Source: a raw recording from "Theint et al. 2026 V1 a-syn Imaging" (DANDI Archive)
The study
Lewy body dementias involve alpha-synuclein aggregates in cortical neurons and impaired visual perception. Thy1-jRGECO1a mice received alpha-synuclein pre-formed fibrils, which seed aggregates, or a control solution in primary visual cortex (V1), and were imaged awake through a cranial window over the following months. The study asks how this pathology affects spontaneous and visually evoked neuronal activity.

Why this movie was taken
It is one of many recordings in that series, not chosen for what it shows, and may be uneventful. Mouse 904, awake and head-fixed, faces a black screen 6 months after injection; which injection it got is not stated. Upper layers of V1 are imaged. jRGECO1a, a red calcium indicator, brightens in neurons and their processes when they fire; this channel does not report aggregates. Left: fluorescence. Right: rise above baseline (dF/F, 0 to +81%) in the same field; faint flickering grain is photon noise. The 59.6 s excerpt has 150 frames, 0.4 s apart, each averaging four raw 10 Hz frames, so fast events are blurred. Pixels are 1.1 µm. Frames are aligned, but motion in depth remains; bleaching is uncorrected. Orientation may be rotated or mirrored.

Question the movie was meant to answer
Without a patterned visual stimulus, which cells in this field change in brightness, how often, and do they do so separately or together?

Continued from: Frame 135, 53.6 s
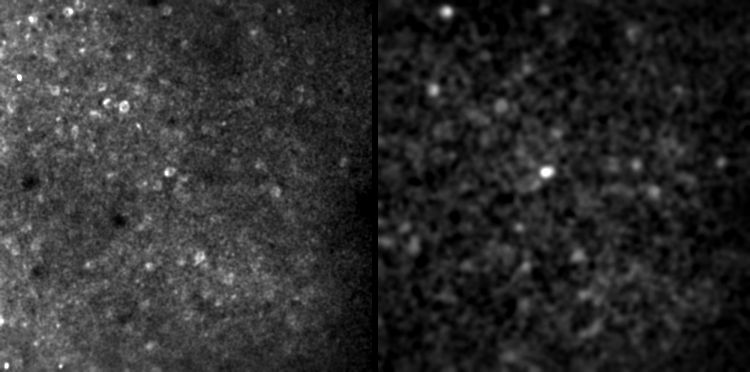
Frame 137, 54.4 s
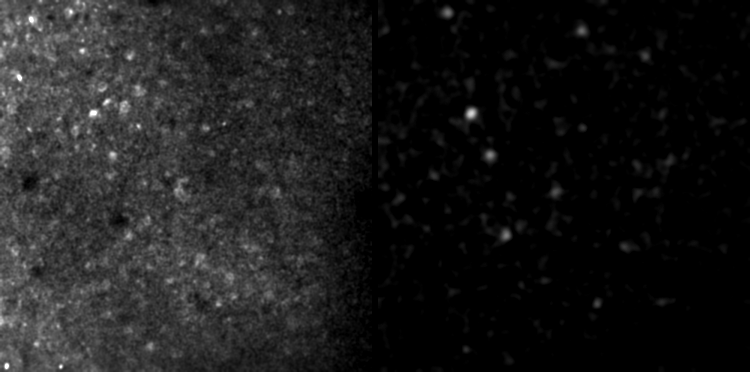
The network drops out of its broad active phase and hands firing to a few different neurons. The central neuron falls from about 84% to 34% above its surroundings by 54.0 s and to baseline by 54.4 s, while ring-shaped somata beside it stay visible, so calcium clearance after a short burst explains the drop. Of the two upper-left neurons, one is near baseline at 54.0 s. The other peaks then, as the signal between somata wanes, so it probably spiked again, and it is still raised at 54.4 s.

By 54.4 s the diffuse signal is almost gone, yet another upper-left neuron switches on strongly within one frame, with weaker cells below it and one near the upper edge. Sparse recruitment again outlasts the shared rise. Near the centre, the dark gap and its neighbouring rings keep their places; only the neuron that had been firing has dimmed. The new onsets against a falling background are therefore best read as spiking, including the weaker ones below the upper-left cell.

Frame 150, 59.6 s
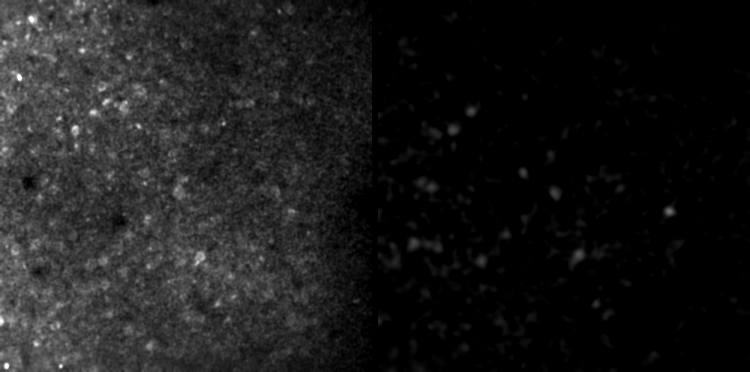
The network alternates between brief single-cell firing and broad rises, and ends sparsely active. By 55.2 s the upper-left neuron from 54.4 s has mostly faded, while the weaker cell below it becomes the strongest in the field, about double its surroundings. That cell was therefore starting to spike at 54.4 s. Signal between somata returns with several lower cells, then everything is silent at 56.0 s.

An upper-right neuron fires strongly at 56.4-56.8 s, the same one that fired at 48.4 and 50.8 s. At 57.6 s an upper-left and a right-side neuron are strongest; the upper-left one leads at 58.0 s as the diffuse signal spreads and the upper-right cell is down, and the upper-right cell is up again, at about half strength, at 58.8 s. Repeated bursts fit; its soma seems to vanish in between because it is dim at rest. By 59.6 s only weak, scattered cells remain, including the upper-left neuron from 54.4 s.

Over the minute, individual bursts are the securest finding. Many cells recur, and they coincide more often than independent timing would produce, with wide moments and complete pauses both commoner than chance. The resting pattern of silent cells hardly changes, so motion does not account for this; what drives it is not recorded.

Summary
Excitatory neurons in upper V1 spike within a shared mesh of dendrites and axons. Each burst admits calcium, which jRGECO1a reports and the cell then clears, usually within one or two 0.4 s frames. Over the minute, most neurons stayed near baseline while small, changing sets fired in turn. Clear single-cell bursts came at 1.2-1.6 s, 11.6 s, 36.4 s, 37.2 s (an upper neuron against quiet surroundings), 44.0 s (a lower neuron as the field fell quiet) and 56.4-56.8 s.

Near silence at about 9.6, 25.6, 33.6, 39.2, 46.8, 51.2 and 56.0 s alternated with wider activity, including 2.0, 10.8, 18.0, 28.4-30.0, 43.2, 50.8 and 53.6 s. About sixteen separated somata were raised at once at 30.0 and 43.2 s. These phases broke up within a few frames, often unevenly, as expected if cells fired different numbers of spikes. Broad rises between somata reached about 5-10% even far from firing cells. The bright specks, presumably lysosomal, changed less (about 8-9% against 13% between the brightest and dimmest frames), so illumination alone does not explain them, and the resting pattern of silent cells barely changed, which leaves little room for large shifts in depth. Shared input, perhaps linked to arousal, could drive them. The movie ends with scattered weak activity.

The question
The movie answers this largely. Neurons throughout the field change in brightness, mostly in brief episodes; 96% of detected rises lasted no more than 0.8 s. Counting rises of at least 15% above the local surroundings, 224 sites fired about three times a minute on average, 56 of them once only. Counting only rises of at least 30%, 166 sites fired, 87 once and 79 more than once. These are sites picked because they brightened at least once, so faint or silent cells are not included. One neuron below centre fired about ten times (including 2.0, 4.4, 7.2, 36.4 and 43.2 s), an upper neuron about seven.

Cells fire both separately and together. The number active at once varies more than if each kept its own rhythm independently (variance 12.9, against at most about 7 with timing shuffled), with nine completely silent frames where fewer than one was expected. Coactivity is thus real but loose: the three lower neurons that fired together at 10.8 s were only weakly correlated over the minute. No synuclein effect can be inferred.

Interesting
1. Signal between somata partly separates from somatic firing. Overall they rise together (correlation 0.66), but the diffuse signal is highest at 29.6 s, when about six cells fire, and strong at 38.8 s with about five; it is low at 50.8 s, when about eleven fire, and barely raised at 42.8 s with fourteen. Dendrites and axons may carry input that fires few local cells; in mouse V1 the neuropil is more coherent than the cells (PMC5519560). Confidence: moderate for the dissociation, low for the cause. Test: image with axon-targeted indicators and a calcium-insensitive reference.

2. Adjacent neurons can fire in turn (31.6-32.0, 45.2-45.6 s) or together (40.4 versus 42.4 s). They may share input but have separate thresholds or inhibition. Confidence: moderate for the timing, low for coupling. Test: faster imaging, and paired recordings or single-cell photostimulation.

3. Wide coactivity and complete pauses both exceed chance, which points to a shared drive that comes and goes within about a second. Arousal or running could supply it, although running engages fewer V1 excitatory neurons in darkness than during visual stimulation (PMC5030095). Confidence: high that firing is not independent, low for arousal. Test: record running, face and pupil alongside the same cells.

